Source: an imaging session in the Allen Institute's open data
# The VIP cells of a running mouse favour one picture in eight

This mouse ran about a kilometre in an hour and all but ignored its task. Running is the best-known way to switch on the VIP interneurons of visual cortex, yet for most of that hour the VIP cells in this patch were nearly silent. What mattered most was which of eight familiar photographs was being flashed. One of them brought most of the population to life. It took about five flashes to do so, and a different picture undid most of the effect within two.

Meanwhile something slower was building up. By the end of the hour the same photograph was twice as effective, and a blank screen supported four times the activity it had before the task. My reading is that these cells receive a shared and growing drive, which most pictures hold in check. The measurements below come from one session in one mouse. The mechanisms are inferences, because no other cell type was recorded.

## The circuit and the experiment

VIP cells, named for the vasoactive intestinal peptide they make, are inhibitory neurons that mainly inhibit other inhibitory neurons. Their chief targets are somatostatin cells, which restrain pyramidal cells and also inhibit VIP cells in return. When the VIP side wins this contest, pyramidal cells are released. Other work shows that locomotion favours VIP cells, and that contrast divides the two types: VIP cells respond to faint gratings and are suppressed by strong ones, while somatostatin cells prefer strong ones (Millman and colleagues, eLife, 2020).

Here 29 VIP cells carrying the calcium indicator GCaMP6f were imaged 175 micrometres deep, in layer 2/3 of the primary visual cortex of a four-month-old male. Thirteen are clear cell bodies. The others are dim or may be bundles of processes, so 29 is an upper limit on the number of neurons. Activity is given as the percentage rise in fluorescence above each cell's quiet level (ΔF/F). A silent cell reads about 2% on this scale.

A picture appeared for a quarter of a second every 0.75 seconds, with grey in between. After a series of typically 12 flashes it changed, and a lick then earned water. There were also 189 flashes omitted without warning. Five minutes of grey came before and after the task, followed by ten showings of a 30-second film. A faint trace of screen light in the recording confirms the stimulus timing to about 30 milliseconds.

The mouse knew the pictures from 11 earlier sessions, but on this day it caught only 6 of 346 changes. It ran for 89% of the task and averaged 28 cm/s. The session therefore shows the circuit in an active animal with almost no rewards or decisions.

## Nearly every cell favours the same picture

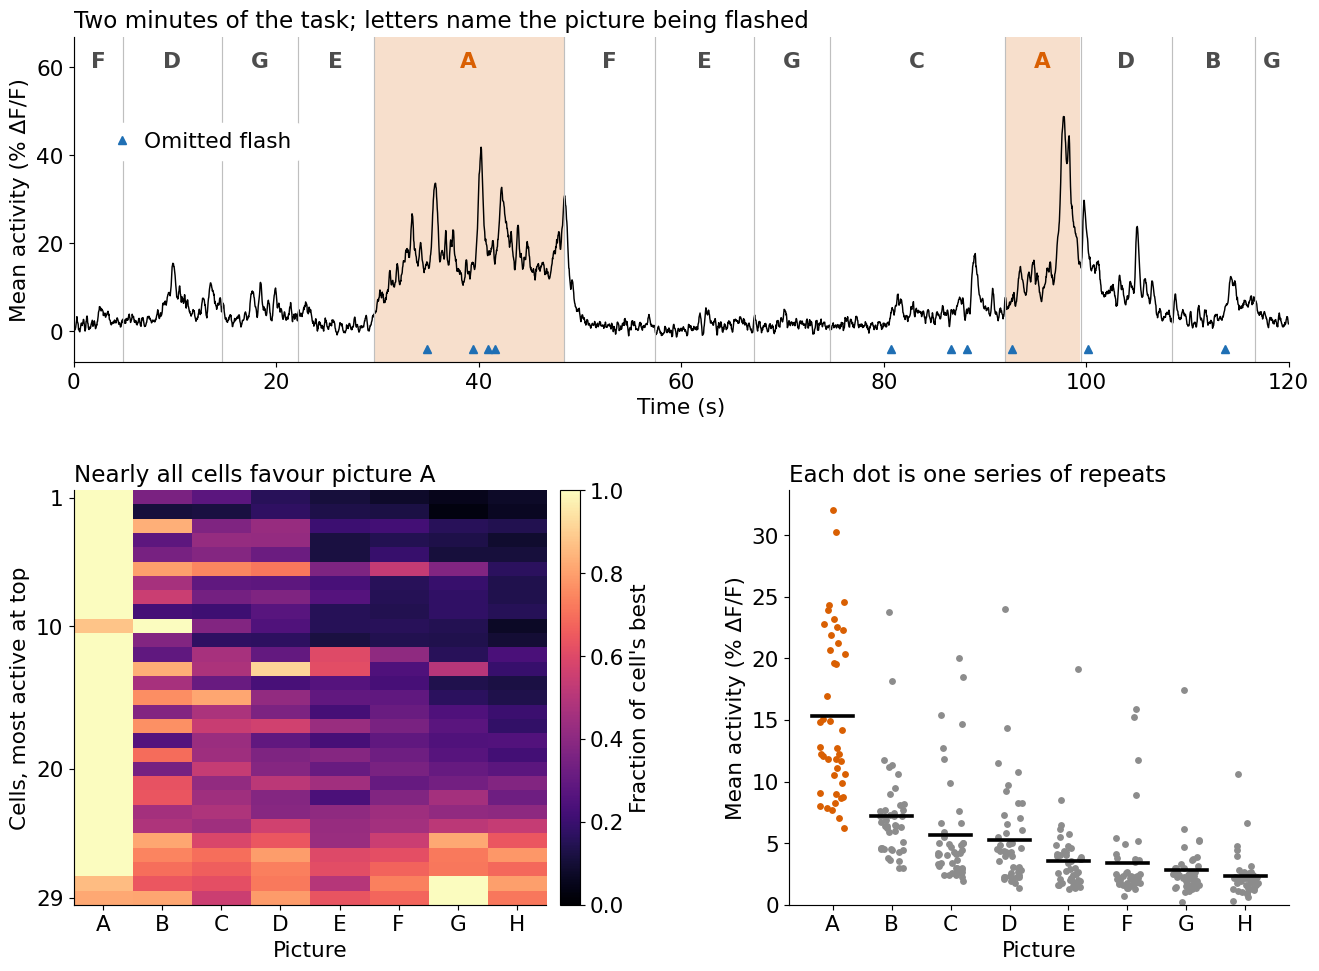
I call the pictures A to H, in order of the activity they allowed. From the fifth flash of a series onward, the population averaged 15.4% under A, with the median cell at 11% and two above 50%. It averaged 7.2% under the runner-up, and only 2.8% and 2.4% under G and H, close to silence. Picture A took up 13% of the task and accounted for 48% of the spiking inferred from calcium transients.

Of the 29 cells, 26 were most active under A, where an even spread of preferences would give three or four. So were 12 of the 13 clear cell bodies. The count was 25 in each of two separate halves of the trials, and 24 after all the glow from surrounding tissue was discounted. Two of the three dissenters barely fired at all. Running speed, pupil size, gaze and brain movement did not differ detectably between pictures. Picture identity predicted 48% of the variation in activity from one series to the next, against 5% or less for pupil size and under 1% for running.

The cells were not exact copies of one another. Their pattern of activity in the grey gaps identified the current picture in 64% of held-out series, against 26% for their average level and 12.5% for guessing. Each cell adds some tuning of its own to a strong common preference.

The simplest explanation is that neighbouring VIP cells look at the same part of the screen and share their inhibitors. Picture A may offer little contrast there, and so recruit few somatostatin cells. This is a guess, since the photographs were not available to inspect. It predicts that VIP cells elsewhere in the visual map would favour other pictures.

## Activity rises slowly and falls quickly

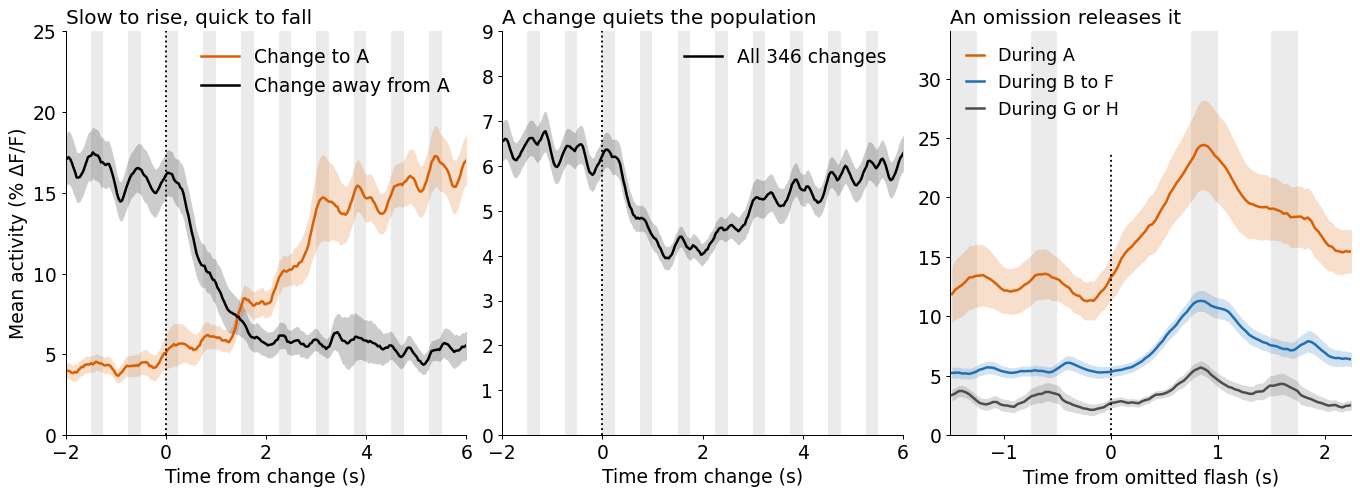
The first flash of A did very little. Over the first five flashes (grey bars in the figure) the population climbed through 5.6%, 6.5%, 8.3%, 11.0% and 14.1%. It then held near 15% for as long as A continued, even beyond 16 repeats. The rise was half complete after 2.4 seconds (95% interval 1.6 to 3.0). When another picture replaced A, the fall was half complete after 0.7 seconds (0.6 to 1.2). The rise was the slower of the two in 17 of the 18 most strongly modulated cells.

Simple accumulation of calcium would make the rise and fall mirror images. Inferred spiking also grew, about fourfold between the first two flashes and the fifth to eighth, with an increase in 38 of 42 series. The indicator does exaggerate high firing rates, and allowing for that narrows the difference in timing without removing it.

One consequence is that a change of picture, the very event the mouse had been trained to report, usually quieted the population. Mean activity fell from 6.3% to 4.3% one to two seconds after a change and had largely recovered by six seconds. All 29 cells dipped on average. The dip remained when A was not involved (5.1% to 3.3%) and when the mouse did not slow down. It was absent at matched moments when the picture stayed the same.

During sustained stimulation, VIP cells are known to grow more responsive over seconds while most somatostatin cells weaken (Heintz and colleagues, Nature Communications, 2022). That would fit here. A fresh picture would recruit unadapted inhibition at once, and repetition would wear it down. Mutual inhibition could then amplify a small VIP advantage over successive flashes.

## An omission reveals what came before it

When a flash was left out, activity climbed through the gap and peaked at 0.84 seconds, just after the next picture arrived. The rise averaged 4.8 percentage points, against 0.1 in an ordinary cycle, and was reliable in 25 cells. This ramp is the standard behaviour of VIP cells with familiar pictures (Garrett and colleagues, eLife, 2020). Evidently it survives in a mouse that has stopped working for reward.

The ramp was far from a fixed alarm signal. The largest tenth of the responses supplied 44% of the total. An omission during A added 9.7 points, while one during G or H added 2.3, although the screen was the same grey and the omission equally unexpected. In both cases it roughly doubled the activity already present. The ordering was imperfect: picture F kept the cells quiet, yet its 15 omissions added 8.3 points on average.

The ramp may reflect recovery from the last picture, with some pictures leaving deeper or longer suppression than others. Electrical recordings in this task likewise show cortical firing ramping straight through the moment of omission (Nitzan and Buzsáki, Science Advances, 2025). Because the rhythm never varied, this session cannot exclude a contribution from learned timing.

## Running is not enough

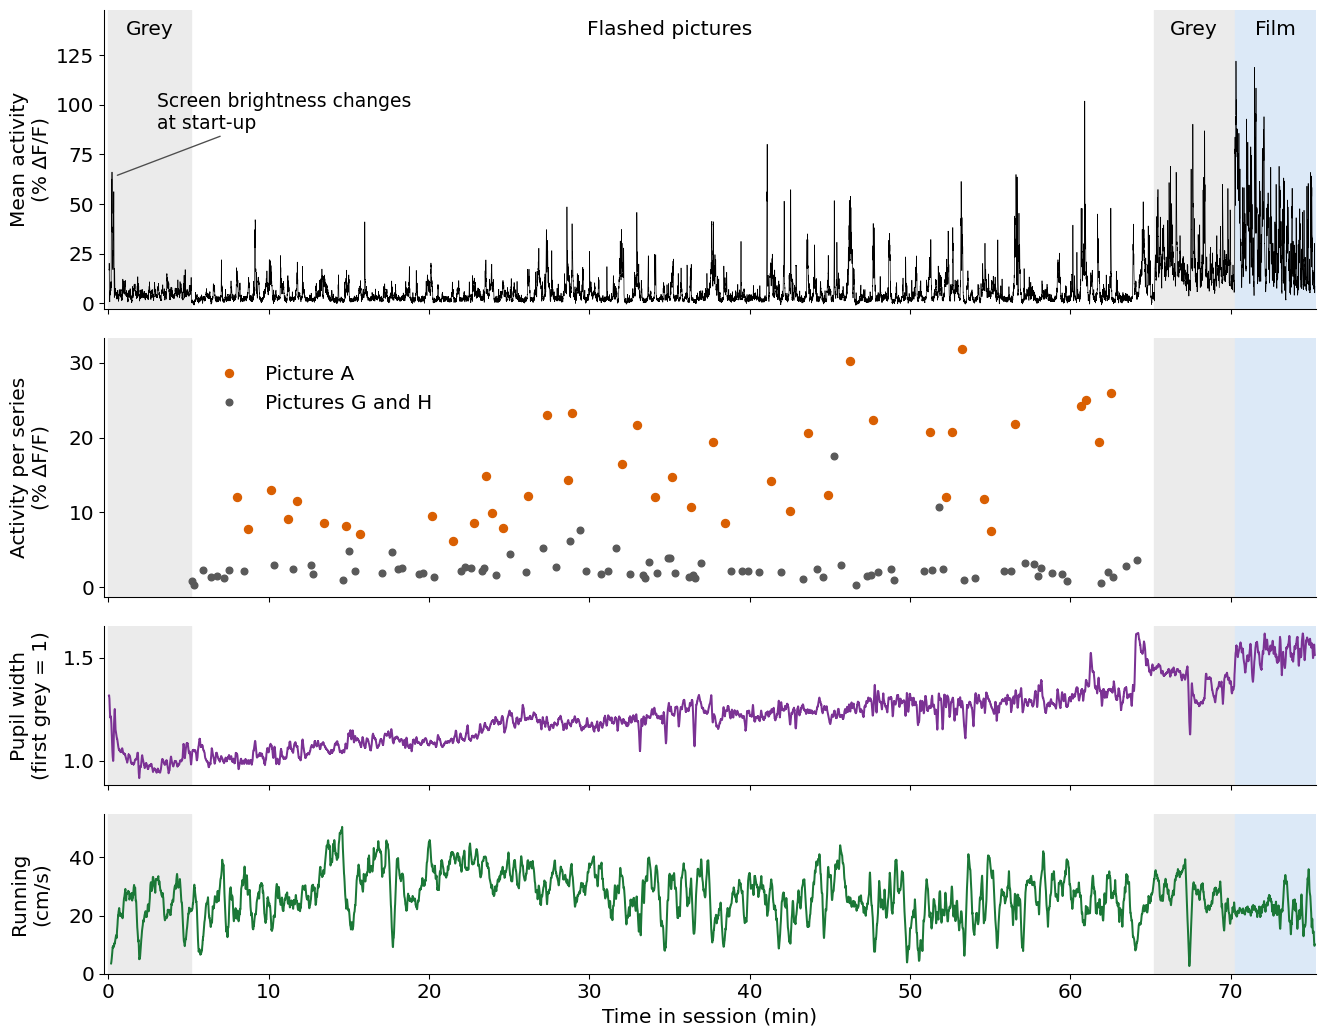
During the task, population activity was uncorrelated with running speed (a correlation of −0.01), and no cell exceeded 0.09. Under G and H the cells stayed near their floor although the mouse was covering almost 30 centimetres a second. Under A they stayed active through its stops, about half a minute in all.

Locomotion did have some influence. Under the other seven pictures, activity was 4.8% during running and 3.3% during stops. In the last six showings of the film, which held nearly all its stops, the figures were 25% and 19%. Activity correlated with speed at 0.30 on the opening grey screen, though only at 0.03 on the closing one. Stops in the task were also brief, the longest 11 seconds, so the cortex may never have reached true rest. Within those limits, running appears to supply a modest drive that visual input can almost entirely override.

## The cells grow more active over the hour

Activity under A rose through the four quarters of the task, from 9.4% to 13.5%, 17.8% and 19.9%. It ended higher in 28 of 29 cells. The omission response doubled too, from 2.7 to 5.5 points, after reaching about 7 in the third quarter. Under G and H nothing changed: 2.5% in the first quarter and 2.4% in the last.

The grey screens exposed the size of this shift. Before the task the population averaged 5.2% on grey, and the first minute of flashes pushed it down to 2.1%. After the task it averaged 20.9% on the same grey, at a similar running speed, and every cell was more active than before. The release was abrupt. Activity was 3.5% over the last ten seconds of flashes and 19% within three seconds of their end. It was still 19% in the fifth minute, too long for a brief rebound.

The value for the opening grey leaves out its first half-minute, when stray light and the pupil indicate that the screen was changing brightness. For ten seconds the population then averaged about 30% with that light discounted, so the cells were capable of strong activity from the start.

The focus probably drifted, since cell bodies ended the task between 23% dimmer and 11% brighter at rest. That is unlikely to explain the growth, which was as large in cells that dimmed as in cells that brightened. Arousal is a better candidate, because the pupil was 38% wider on the second grey screen than on the first. Sustained dilation is known to accompany activity in cortical acetylcholine fibres (Reimer and colleagues, Nature Communications, 2016). But pupil size and elapsed time rose together, and faster pupil fluctuations did not predict the size of omission responses. An hour of stimulation gradually weakening inhibition would fit as well.

Late in the session, picture A and plain grey gave almost the same activity, as if A simply failed to suppress the cells. Early on, however, A gave nearly twice the activity of the opening grey. It may therefore also excite them.

## Sparse firing, shared bursts

The median cell produced 1.2 detectable calcium events a minute during the task, with a range of 0.1 to 10. In 77% of flash cycles no cell produced one. Half of all inferred spiking fell in just 2.5% of the cycles. Steady low-rate firing would escape this count, but the large events were plainly concentrated.

On 59 occasions the population mean jumped by at least 20 points. These bursts lasted one to two seconds and recruited a median of 14 cells. The same cells shifted out of step with one another gave about one burst in the hour. Of the 59, 41 came during A or just after an omission, periods that together covered 19% of the task. They were not accompanied by extra brain movement.

Bursts followed the slow growth in activity. There were none on the opening grey after its first half-minute, 15 in the first half of the task, 44 in the second, and nearly five a minute on the closing grey. The typical correlation between two cells rose from 0.04 on the first grey screen, when most were silent, to 0.30 on the second. A threshold would produce this pattern: once enough VIP cells fire to quiet their common inhibitors, the rest are freed together. A shared burst of excitation from elsewhere would look much the same.

## The film drives the cells, and repetition weakens it

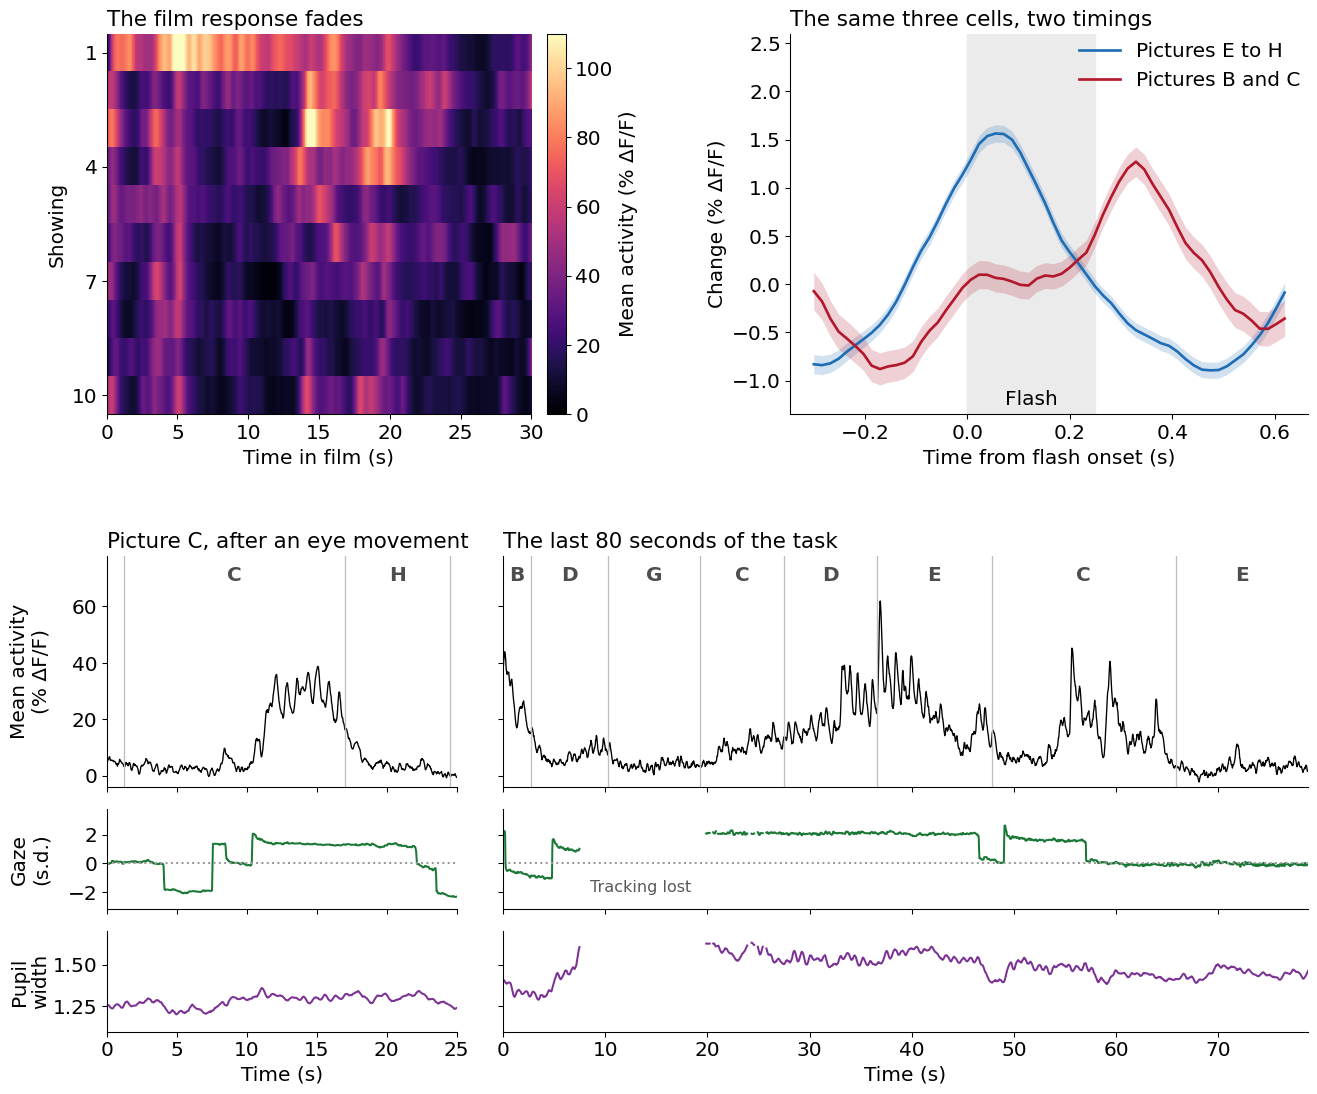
The film held the population at 31% on average, against 21% for the grey just before it and 5.7% for the task, and raised the median event rate to 15 a minute. Twenty-five cells followed particular moments reliably. A cell's time course on alternate showings correlated with its own at a median of 0.73, and with that of another cell at 0.32, so each had favourite scenes.

Repetition now worked in the opposite direction. Activity fell from 56% on the first showing to 21% over the last three, the level of the preceding grey screen. Every cell declined, while average speed and pupil size stayed steady. The mouse paused more often later on, but the decline was much the same during running alone. The same neurons thus grew more active over seconds of a repeated photograph and less active over minutes of a repeated film.

Novel pictures are known to excite VIP cells where familiar ones suppress them (Garrett and colleagues, 2020). The film, probably less familiar than the photographs, may have been losing its novelty. Ordinary adaptation to motion could also explain the decline.

## The cells, and the moments, that broke the pattern

The familiar description of VIP cells ramping up before each flash clearly fitted only three of the 13 cell bodies. Under the weak pictures E to H, these began rising about 0.2 seconds before the flash and peaked 0.06 seconds after its onset. They were also the three most active cells on the opening grey screen, at 14% to 25%. Four other cell bodies peaked at 0.36 seconds, after the picture had gone, chiefly under A to D. Both rhythms were small, typically a few points. Timing depended on the picture as well as the cell: under B and C, two of the three ramping cells also peaked late, at about 0.34 seconds. The ramping cells probably sit above threshold at rest, so that a suppressive flash interrupts them. The late peak may be excitation from the picture, or a rebound from it.

One cell read 2% through the task and 4% on the closing grey, then 31% during the film. Judged on the task alone, it would have been called inactive. The only active cell to prefer picture B was its converse, reaching 35% on the closing grey and dropping to 11% in the film. The most selective signal of all came from what looks like a knot of processes. It reached 56% under A against 2% to 9% under the other pictures, and it also had the largest omission response.

Weak pictures occasionally drove the population too. About 70 seconds before the task ended, the pupil widened by nearly a fifth. Some 20 seconds later, 19 successive flashes of D and E each evoked a rise, averaging 6 points where the usual figure was near zero. Activity exceeded 20%, against the usual 3% to 5%. But the eye had also turned, and for about half a minute it stayed farther to one side than in 98% of the task. When E returned, with the eye centred and the pupil still wide, activity was 3%.

Shorter episodes needed no such dilation. Once under C and once under F, an eye movement to the same side was followed within two seconds by activity above 25%, while the pupil widened only 4% and 8%. Before the late episode, flashes of A to D evoked rises of 2.1 points with the eye turned well to that side, against 0.5 otherwise. These episodes were noticed after the fact, and arousal may have contributed. But turning the eye brings a different part of the picture into the cells' view, which may be enough to make a weak picture a strong one.

## What this means for the circuit

VIP cells are often treated as messengers of running, arousal or surprise. In this patch of cortex, how much of any such message got through depended on the picture being shown, on how long it had been repeating and probably on where the eye pointed. If these cells release pyramidal cells as they do in other experiments, that release was local to certain scenes, took seconds to develop and was withdrawn as soon as the scene changed. Recording somatostatin cells in the same patch would test the idea. They should respond least to picture A, weaken over its first five flashes and recover when it is replaced.

